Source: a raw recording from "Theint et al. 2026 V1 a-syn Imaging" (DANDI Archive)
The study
Thy1-jRGECO1a mice received alpha-synuclein pre-formed fibrils, which seed aggregates like those in Lewy body dementias, or a control solution in primary visual cortex (V1). They were imaged awake through a cranial window over the following months, to study spontaneous and visually evoked neuronal activity.

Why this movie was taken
It is one of many recordings, 6 months after injection, in upper layers of V1 of an awake head-fixed mouse; the file does not say which injection it got. Gratings drifting in one of 8 directions were shown to the opposite eye for 1 s, with 3 s of gray between; onset times and directions are not in the file. Two-photon imaging of jRGECO1a, a calcium indicator that brightens when neurons and their processes fire; it does not report aggregates. Left: fluorescence. Right: the same field as dF/F over each pixel's 30th percentile, black 0% to white +102%, smoothed; faint flickering grain is photon noise. The clip is a 59.6 s excerpt, 150 frames, each averaging 4 raw frames taken at 10 Hz (0.4 s per frame). Pixels 1.1 µm. In-plane motion was aligned; motion in depth remains; bleaching uncorrected. Not chosen for content; may be uneventful.

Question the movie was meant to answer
Which cells or processes change brightness while gratings are shown, when, and how strongly?

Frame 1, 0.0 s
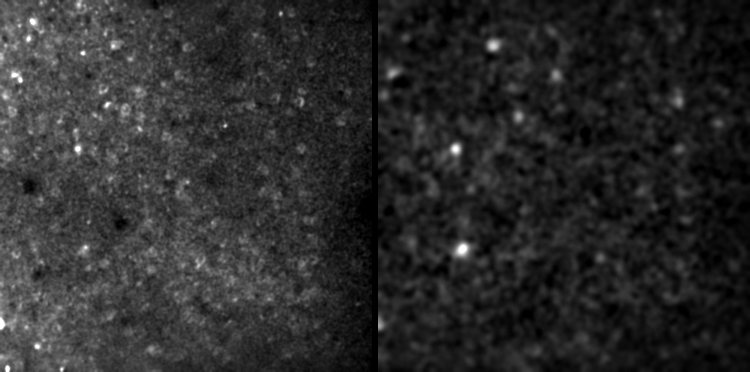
Excitatory neurons in upper V1 of an awake mouse are mostly quiet here, with a few individual cells active. Many somata appear as faint rings in the fluorescence because jRGECO1a fills the cytoplasm and is largely excluded from the nucleus. The haze between them is neuropil, the dendrites and axons too fine to resolve, and the round dark gaps are probably blood vessels. Some small, constantly bright spots may be processes cut in cross-section or accumulated indicator, so brightness alone does not mean firing.

When a neuron spikes, calcium enters through voltage-gated channels and the indicator brightens quickly. In published Thy1-jRGECO1a lines the signal falls by half within about 0.11–0.18 s after a visual response (PMC6181368), so a cell that stays bright for several frames has probably kept spiking. In mouse V1, many neurons prefer particular grating directions, so each stimulus should recruit a different sparse subset, on top of spontaneous and running- or arousal-related activity. The experiment asks whether seeded alpha-synuclein pathology alters this; aggregates are not visible, and this animal's treatment is unknown.

At this moment, two compact sources approach the top of the dF/F scale, a third at a ring-shaped soma is nearly as strong, and several others are weaker. One spot at the field's edge has a dark flank, suggesting tissue movement. The neuropil shows no common rise, and one frame cannot separate visual from spontaneous firing.

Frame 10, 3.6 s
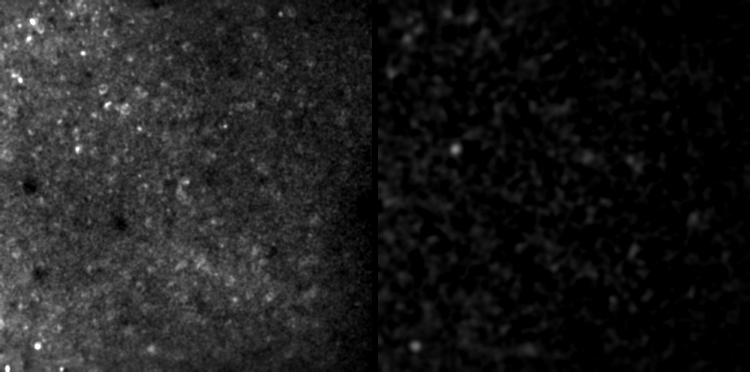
The network passes through a rise in activity in which different neurons take turns, and then falls nearly silent. Two of the three strongest sources at the start have faded by 0.8 s, while the third, the ring-shaped soma, stays bright through 1.6 s, probably from repeated spiking. Between 1.2 and 1.6 s more cells join, including another ring-shaped soma, giving about seven strong sources at once. By 2.0 s another set has largely taken over, three of its members near or beyond the top of the dF/F scale, and most of these dim by 2.4 s. A weaker pair low in the field, one near each lower corner, appears at 2.8 s. This clustering could be a grating response or a spontaneous, arousal-linked episode, and without onset times neither can be favoured.

By 3.6 s only two weak sources remain. One was strong at the start, then dark, so it has probably fired again; the other belongs to the late pair. The neuropil also drops toward or below baseline, consistent with less shared input, although a shift in depth could contribute.

The edge spot I tentatively attributed to movement is bright in most frames from 0.4 to 2.4 s and then fades, which better fits a calcium transient.

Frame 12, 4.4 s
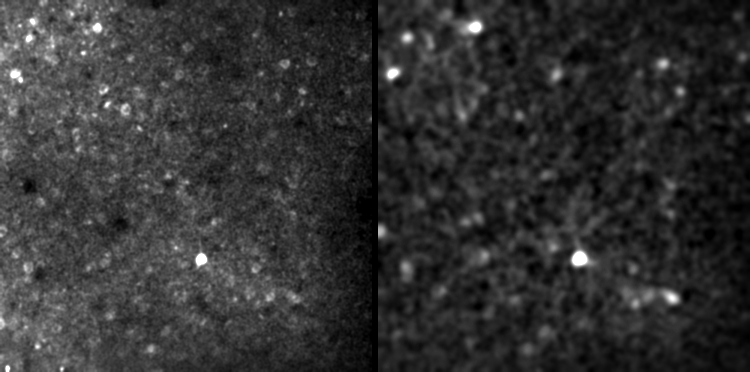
The network leaves its silence with its largest group event so far, led by one strongly firing neuron. Its soma is only faintly raised at 4.0 s, but by 4.4 s it exceeds the top of the dF/F scale. So large a rise in 0.4 s probably reflects a burst of spikes rather than a single one. A thin process leaves the soma and seems to fan into faint branches, with a shorter one at its side. Spikes spreading back into the dendrites could admit calcium there, although overlapping neuropil may contribute.

It does not fire alone: at 4.4 s sources near the top of the field, at its edge and low on the far side also reach or nearly reach the top of the scale, with a dozen or so weaker ones. Recruitment is staggered, as an adjacent pair, one a ring-shaped soma, brightens at 4.0 s and fades by 4.4 s. The source at the field's edge is active in both frames.

The neuropil rises with the group, as returning shared input would produce. The sources seen at 3.6 s have faded, which ordinary calcium clearance allows within 0.4 s, although a small depth shift cannot be excluded. A grating response is possible but unproven.

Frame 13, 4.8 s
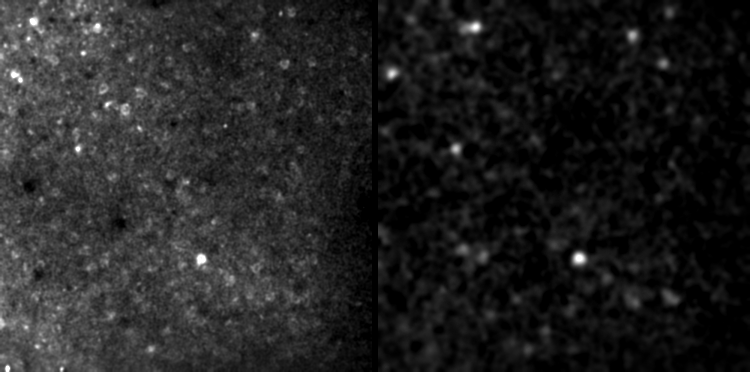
The burst neuron is already recovering: its soma has dropped from beyond the dF/F scale to near its top, while the process leaving it has almost vanished, with only a trace of the fan left. Calcium is probably being pumped out and buffered, perhaps after a few further spikes, since this indicator usually loses more of its signal in 0.4 s. Thin dendrites usually clear calcium faster than a soma because they have more membrane per volume, but their weaker signal would also sink into the noise sooner.

Activity is passing to other cells. Two sources that were near baseline at 4.4 s are now clearly bright, one at a small soma near the top of the field, while the source at the field's edge and several other cells fade. Two others stay bright.

The neuropil falls sharply across the field, as shared input ending would produce. The fall is within what calcium clearance allows, since half-decay in Thy1-jRGECO1a mice is only about 0.11–0.18 s (PMC6181368). The cells and gaps in focus change little, so a depth shift is possible but not needed to explain it.

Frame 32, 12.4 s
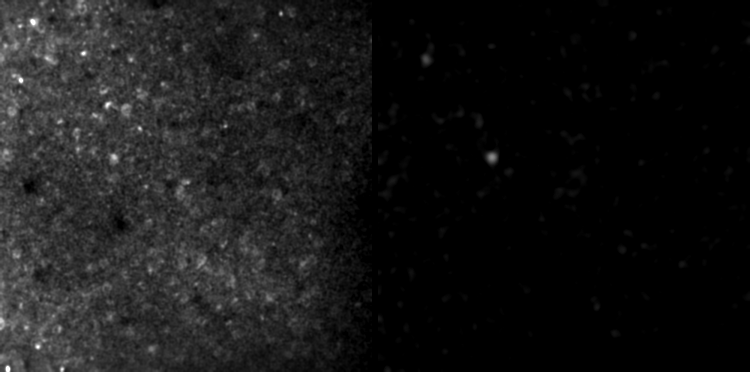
The network settles into a long quiet stretch broken by small, sparse events. The burst neuron's soma is back near baseline by 6.0 s, so it has cleared its calcium without a visible second burst. The other strong sources have faded too, except one ring-shaped soma near the top, still raised then.

By 7.2 s almost no cell stands out. The neuropil lifts modestly at 7.6–8.4 s with a few moderate sources, then falls back by 8.8 s. At 9.6 s a soma low in the field fires more strongly, and by 10.0 s it and a cell further up are only moderately bright; both subside by 11.2 s. At 12.4 s a different soma brightens alone, with one weaker source.

If gratings ran at their 4 s spacing, at least one occurred here, so it probably drove few of these cells strongly, although brief responses could be missed. Such failures are not surprising in single trials, because V1 responses vary with the animal's state and with how well the stimulus matches each cell. The neuropil is weakest around 8.8–9.2 s and again near 12.4 s, consistent with little shared input. Several fluorescent spots persist without dF/F signal, supporting accumulated or structural brightness rather than firing.

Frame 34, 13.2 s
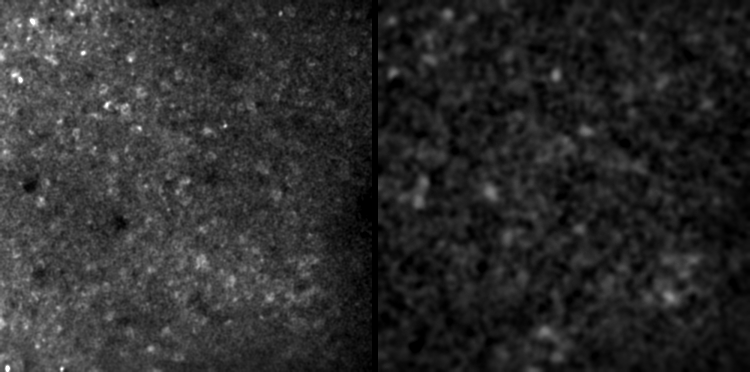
The network leaves its quiet state through a broad rise, unlike the sparse firing before it. The soma active alone at 12.4 s weakens by 12.8 s and is lost by 13.2 s. At 12.8 s the soma that burst at 4.4 s brightens again, far more weakly, together with several others, and the neuropil begins to lift. By 13.2 s the neuropil is raised across nearly the whole field, and scattered sources, none strong, stand only modestly above it. Mean fluorescence has gained about 20% since 12.4 s.

A diffuse rise with little somatic firing would fit many fine axons and dendrites receiving shared input, from a grating or an arousal or running episode, while few local cells spike hard. In mouse layer 2/3, neuropil responds to gratings more reliably than neighbouring somata and is coherent over at least 200 µm (PMC5519560).

Movement explains the rise less well. The rings and gaps in focus change no more than usual between these frames, and the dim margin keeps its share of the field's brightness, so it has not encroached. The fading soma is also within the indicator's normal decay. A small depth shift remains possible.

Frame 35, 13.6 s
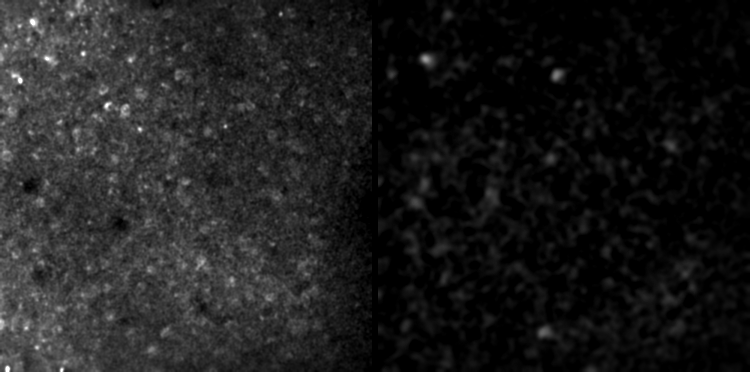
The broad rise ends abruptly: within 0.4 s the neuropil drops from raised almost everywhere to only slightly above or below baseline, and most of the modest sources go with it, including the group of somata low in the field. This fits shared input stopping. In Thy1-jRGECO1a mice the signal halves within about 0.11–0.18 s (PMC6181368), so most of a brief rise can clear between frames. The cells in focus change no more than usual, and constantly bright spots do not dim, so tissue movement is not needed to explain the fall, though it cannot be excluded.

A few cells behave independently. One compact source near the top brightens to become the strongest, against the general fall, which favours firing. A ring-shaped soma nearby holds its signal, probably from continued or very recent spiking. A brief neuropil rise with few strongly firing somata suggests synaptic input that was mostly subthreshold for the cells in this plane.

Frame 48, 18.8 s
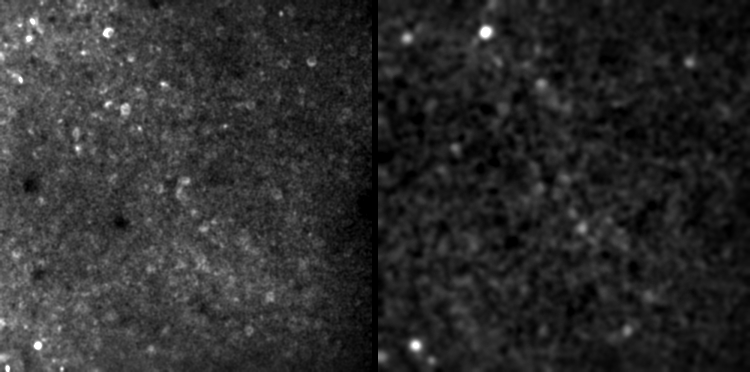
The network rises again, falls into its deepest silence so far and then recovers as different neurons fire in turn. Both cells still active at 13.6 s have faded by 14.4 s, when a ring-shaped soma fires strongly over a raised neuropil. It was already bright at 14.0 s, and at 14.8 s a pair low in the field, one near each lower corner, follows it. The same pair was active together at 2.8 s, 12.0 s earlier, which is three grating intervals. By 16.0 s nearly all cells and neuropil are at or below baseline, as withdrawn shared input would produce.

Two neurons fire repeatedly. The 14.4 s soma brightens again at 16.8–17.6 s, more weakly. The lower-corner member of the pair is bright through 15.2 s, lost by 16.0 s, modest at 18.0 s and much stronger at 18.8 s, which probably reflects separate bouts of spiking. By 18.8 s a ring-shaped soma near the top, not evident at 18.0 s, exceeds the dF/F scale, probably through a burst, and several other cells join.

The neuropil also lifts at 18.8 s. In-focus structure changes more than usual then, so movement may contribute. At least one grating should fall here; the repeat of the pair after a whole number of intervals makes a visual response plausible.

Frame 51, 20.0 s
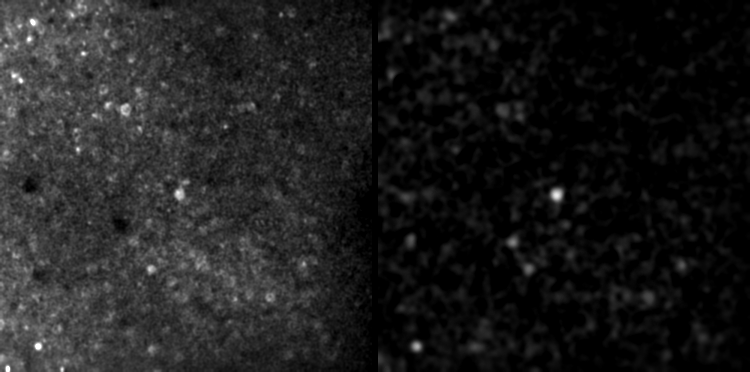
Firing passes from one neuron to another while the background activity drains away. The ring-shaped soma near the top stays beyond the dF/F scale through 19.2 s, probably sustained by further spikes. A faint line runs from it then, possibly a calcium-loaded dendrite. The soma weakens by 19.6 s and is lost by 20.0 s. A ring-shaped soma low in the field fires more briefly, peaking at 19.2 s and largely fading by 19.6 s. The compact source near the lower corner is still bright at 19.6 s; decline this slow, with an indicator that halves in 0.2 s or less, suggests that spiking tapered off rather than stopped.

A mid-field soma, only weakly raised at 19.6 s, becomes the strongest source at 20.0 s. Its rise against the general dimming favours a burst, though refocusing could add to it.

The neuropil stays raised at 19.2 s, then falls in steps to or below baseline almost everywhere. Shared input ending would produce this, and the top soma's loss over 0.8 s is ordinary clearance. Structure in focus changes somewhat more than usual by 20.0 s, so a small depth shift may exaggerate the loss. Most of the group had risen together at 18.8–19.2 s, as a common drive would make them do.

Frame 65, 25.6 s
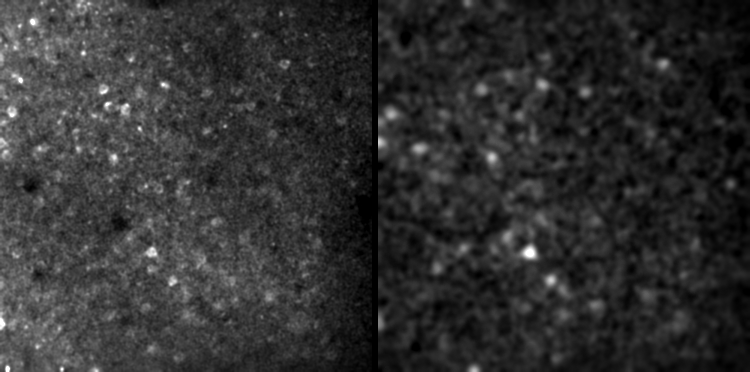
The network produces two short events, sinks into another deep lull, then many neurons become active together. The mid-field soma that peaked at 20.0 s weakens by 20.8 s and is nearly gone by 22.0 s. An adjacent pair near the top brightens at 21.2 s with a modest neuropil rise. The strongest event comes at 22.4 s, when two somata left of mid-field jump to the top of the dF/F scale or beyond, with several weaker cells. Both are nearly lost by 22.8 s, so these were probably brief bursts. The compact source near the lower corner peaks at 23.2 s and fades by 24.0 s. Its last three bouts, at 14.8–15.2, 18.8–19.2 and 23.2 s, are about 4 s apart, the spacing of the gratings.

After near silence at 24.0–24.8 s, more than ten sources stand out at 25.6 s over raised neuropil. One beside a dark gap exceeds the dF/F scale, and one of the 22.4 s somata is active again. Shared visual or arousal-related input could recruit such a group, and the strongest cell probably burst. The structure in focus changes no more than usual, so movement is a weak explanation for the rise. The 4 s spacing of the corner source makes a grating contribution likely there, but does not identify which of the other cells it drove.

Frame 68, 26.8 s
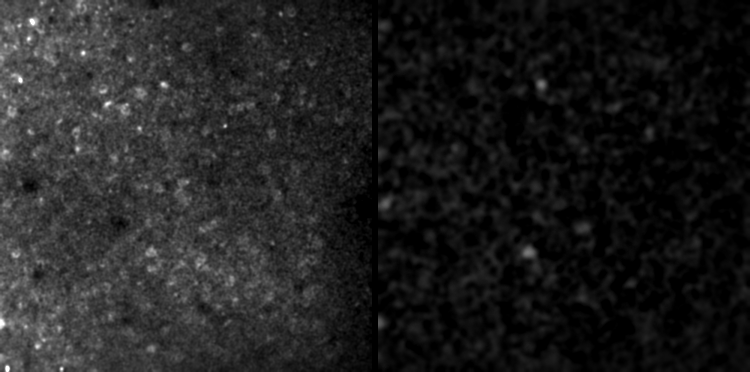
The group episode continues with changing members, then collapses into near silence. The soma beside the dark gap stays beyond the dF/F scale through 26.4 s, so it probably kept spiking rather than firing one brief burst. A soma further up peaks at 26.0 s and declines, while another between them, not distinct at 25.6 s, appears at 26.0 s and strengthens by 26.4 s. Such staggering fits neurons receiving overlapping input but firing at different times. Activity lasting about a second could match a 1 s grating, but also a spontaneous or arousal-linked episode.

By 26.8 s the strongest soma is only modestly raised and the neuropil is near or below baseline almost everywhere. Firing probably stopped: with a half-decay of roughly 0.11–0.18 s in Thy1-jRGECO1a mice (PMC6181368), most of the signal can clear within one 0.4 s frame. The structure in focus changes no more than usual across this drop. A compact source near the top dims at 26.0 s and returns at 26.4 s, which could be a second bout of firing or a slight change of focus.

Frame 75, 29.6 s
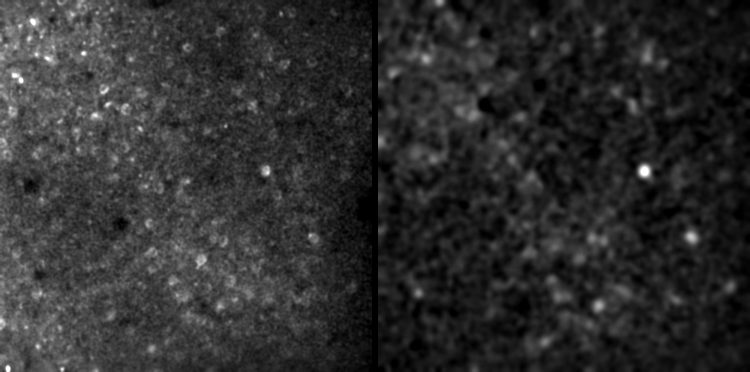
The network is nearly silent at 27.2 s, apart from a weak return of the lower-corner source 4.0 s after its last bout, and then activity comes back cell by cell. At 27.6 s the compact source near the top fires alone. A few scattered sources appear at 28.0 s. One of two neighbouring cells near the field's edge is brighter then, but by 28.8 s the other has taken over and stays bright through 29.6 s, probably from continued spiking. A soma nearer mid-field is strong at 28.8 s, weak at 29.2 s and lost by 29.6 s.

The clearest event is a soma faintly raised at 28.8 s that brightens steadily and exceeds the dF/F scale by 29.6 s. This stepwise climb suggests sustained or accelerating spiking, since calcium from single spikes would clear between frames.

The neuropil lifts from 28.8 s and becomes patchy, as returning shared input could produce. The compact source near the top has meanwhile dropped to or below its own baseline, as a slight change of depth there would cause, although the rest of the structure in focus changes little. The staggered onsets do not identify a grating response.

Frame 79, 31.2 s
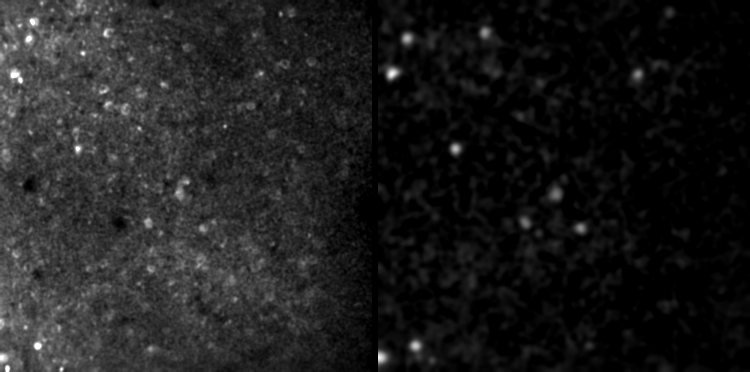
Firing moves from a few strongly active neurons to a new, scattered group as the neuropil drains away. The soma that peaked at 29.6 s is weaker by 30.0 s and gone by 30.4 s, consistent with calcium clearing after its spikes. The soma beside the dark gap that burst at 25.6–26.4 s exceeds the dF/F scale again at 30.0 and 30.4 s, about 4 s later, and two neighbouring sources above it brighten at 30.4 s. By 30.8 s it is almost lost, a fall that ordinary decay of this indicator allows once a burst stops.

Four sources that stand out at 30.8 s, including the ring-shaped soma near the top and the lower-corner source, persist at 31.2 s, and about six join them. Several of these cells were active together at 18.8–19.2 s, 12.0 s earlier. The return of the same subset after three grating intervals, against falling neuropil, favours firing driven by a recurring input, most simply a grating, perhaps of the same direction. A return of the tissue to the same depth could add to the resemblance, but the structure between the active cells does not change unusually.

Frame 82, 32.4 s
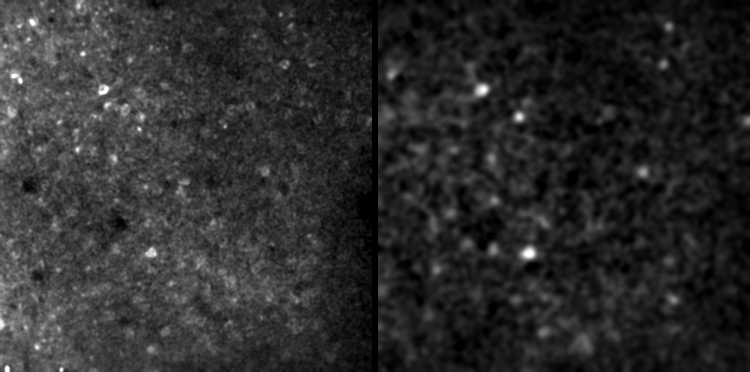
The group of neurons recruited at 30.8–31.2 s falls quiet, and after a short pause other cells begin firing. By 31.6 s most of the group has dimmed together, leaving faint residues that fit calcium clearing after brief spiking. Many of the same ring-shaped somata remain visible, so refocusing is a weak explanation. One compact mid-field source holds its signal through 31.6 s, weakens at 32.0 s and is nearly lost by 32.4 s.

A new source appears above it at 32.0 s and strengthens by 32.4 s, when two somata join near the top of the dF/F scale, probably through bursts. The upper one already showed as a dim ring, which favours real firing. The lower one is the soma beside the dark gap, now in its third bout after those at 25.6–26.4 and 30.0–30.4 s, so it is among the most active cells here.

The neuropil recovers slightly at 32.0 s and rises across most of the field by 32.4 s. Shared visual or arousal-related input would fit. Movement could contribute, as the structure in focus changes a little more than usual. This bout comes only about 2 s after the last one, so it is unlikely to follow a new grating in the same way.

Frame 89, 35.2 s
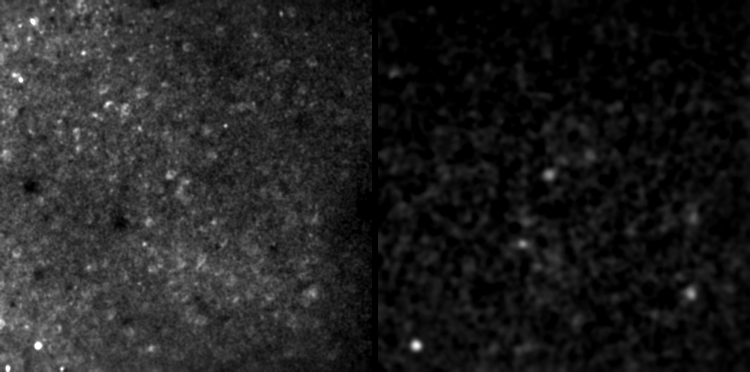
The network builds to a stronger group episode, then falls toward quiet with a few late cells. The soma beside the dark gap keeps brightening until it is well beyond the dF/F scale at 33.2 s, which favours sustained spiking. The upper soma fades meanwhile. By 33.2 s a cell at the field's edge, a ring-shaped soma near the top, one above the bursting soma and one low on the far side also fire strongly, and the neuropil is high.

The top soma is still bright at 33.6–34.0 s and only weakly raised by 34.4 s, while its ring stays visible, so its calcium probably cleared after firing. Another soma above mid-field joins at 34.0 s. A soma near a different dark gap leads at 34.4 s. By 34.8 s it has faded and two cells low in the field, one near each lower corner, brighten; both persist at 35.2 s as the neuropil drains, favouring individual firing. This is the pair already seen at 2.8 and 14.8 s, so it has returned after 12.0 and 20.0 s, both whole numbers of grating intervals. That makes a visually driven response the best explanation for the pair.

The 32.4–33.6 s episode, which falls between such beats, is more likely spontaneous or arousal-linked.

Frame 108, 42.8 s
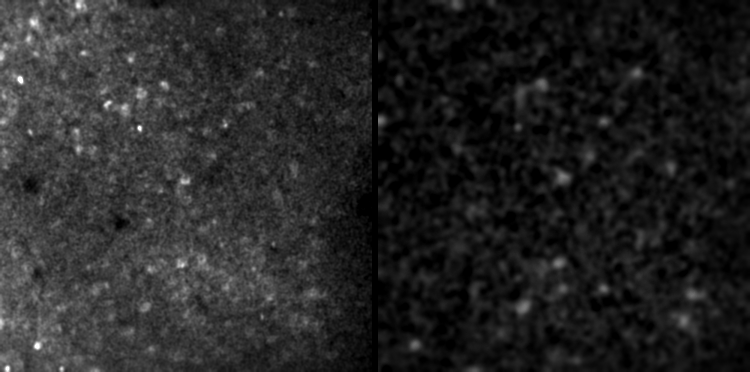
The network returns to sparse, sequential firing in which earlier subsets reappear, then ends in a diffuse rise. A ring-shaped soma low in the field exceeds the dF/F scale at 36.4 s, alongside a weaker cluster near the top. These are lost by 37.6 s, when an adjacent pair near the top fires strongly through 38.0 s, although the neuropil is near or below baseline. The same pair was active at 21.2 s. At 38.8–39.2 s the top soma and the lower-corner source fire together, as they did at 18.8 and 30.8 s, exactly 20.0 and 8.0 s earlier. Almost nothing remains at 40.4 s. A few cells return at 41.6 s, one strongly.

The lower-corner source now keeps close to a 4 s rhythm: it is bright at 34.8–35.2, 39.2 and 43.2 s, only rising at 42.8 s, and silent between. A grating every 4 s would drive it this way, and firing on nearly every cycle suggests weak preference for direction. Spontaneous spiking or drifting depth would not be expected to keep such time.

By 42.8 s about ten sources are only modestly raised over lifted neuropil. Shared input falls at the same point in the 4 s cycle as before, so it probably contributes, but constantly bright spots dim a little, which also suggests a small depth shift.

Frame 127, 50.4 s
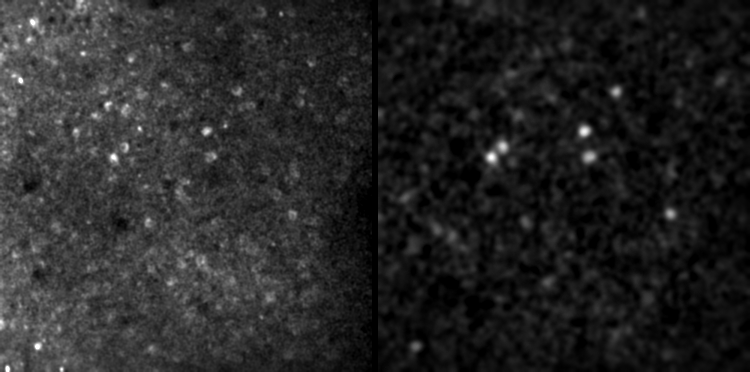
The network passes through another deep lull, then recovers through small, changing sets of neurons and a strong brief event. By 44.0 s almost every cell and nearly all the neuropil are at or below baseline, as lost shared input would produce; the lower-corner source is the last to fire, at 43.2 s.

Different cells are then raised at 45.2 and 46.4 s. At 46.8 s the pair near the two lower corners fires again, 12.0 s after 34.8 s, which strengthens its link to the gratings. One soma above mid-field is modest at 47.6–48.4 s and strong at 50.0–50.4 s. The compact source left of mid-field exceeds the scale at 48.4–48.8 s. At 49.2 s a ring-shaped soma low in the field fires over raised neuropil and is lost by 50.4 s.

The strongest event comes at 49.6 s, when the adjacent top pair active at 37.6 s, 12.0 s earlier, exceeds the scale beside another soma near the top; both have faded by 50.0 s. At 50.4 s about six sources stand out, including an adjacent pair left of mid-field. The neuropil is little higher than at 50.0 s, which favours firing in these individual cells. The repeat after three grating intervals suggests that a grating helped recruit the top pair.

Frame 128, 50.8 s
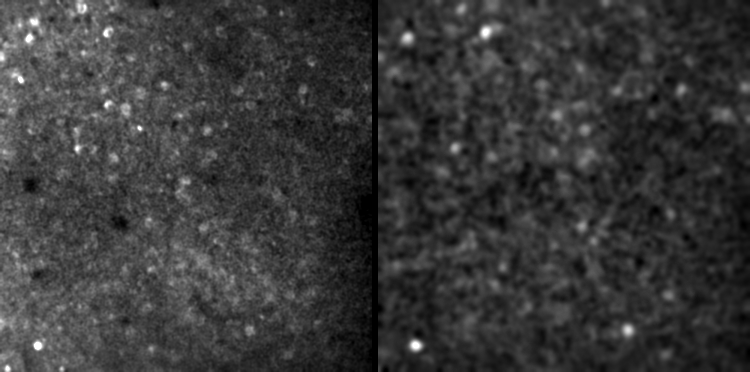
Activity passes from the sparse group to other neurons within 0.4 s, and the incoming set is one seen before. The main sources of 50.4 s drop together: the upper cell of the adjacent pair is lost, while its partner and the soma above mid-field keep only weak signal. Calcium clearance after spiking would leave such residues, and in Thy1-jRGECO1a mice it is fast enough to do so (PMC6181368).

The lower-corner source, the ring-shaped soma near the top and several companions rise together. They were active together at 18.8, 30.8 and 38.8 s, so the subset has returned after 32, 20 and 12 s, all multiples of the 4 s grating interval. A stimulus that recurs, probably at a direction these cells share, explains this better than chance firing or drift.

The neuropil rises to its highest level of the movie so far. It is brighter in proportion to local fluorescence, as calcium or focus would make it, rather than by an equal amount everywhere, as stray screen light would. The structure in focus changes more here than between other frames so far, so a depth shift probably contributes to the rise and to some of the exchange. Running or arousal set off by the grating could cause both.

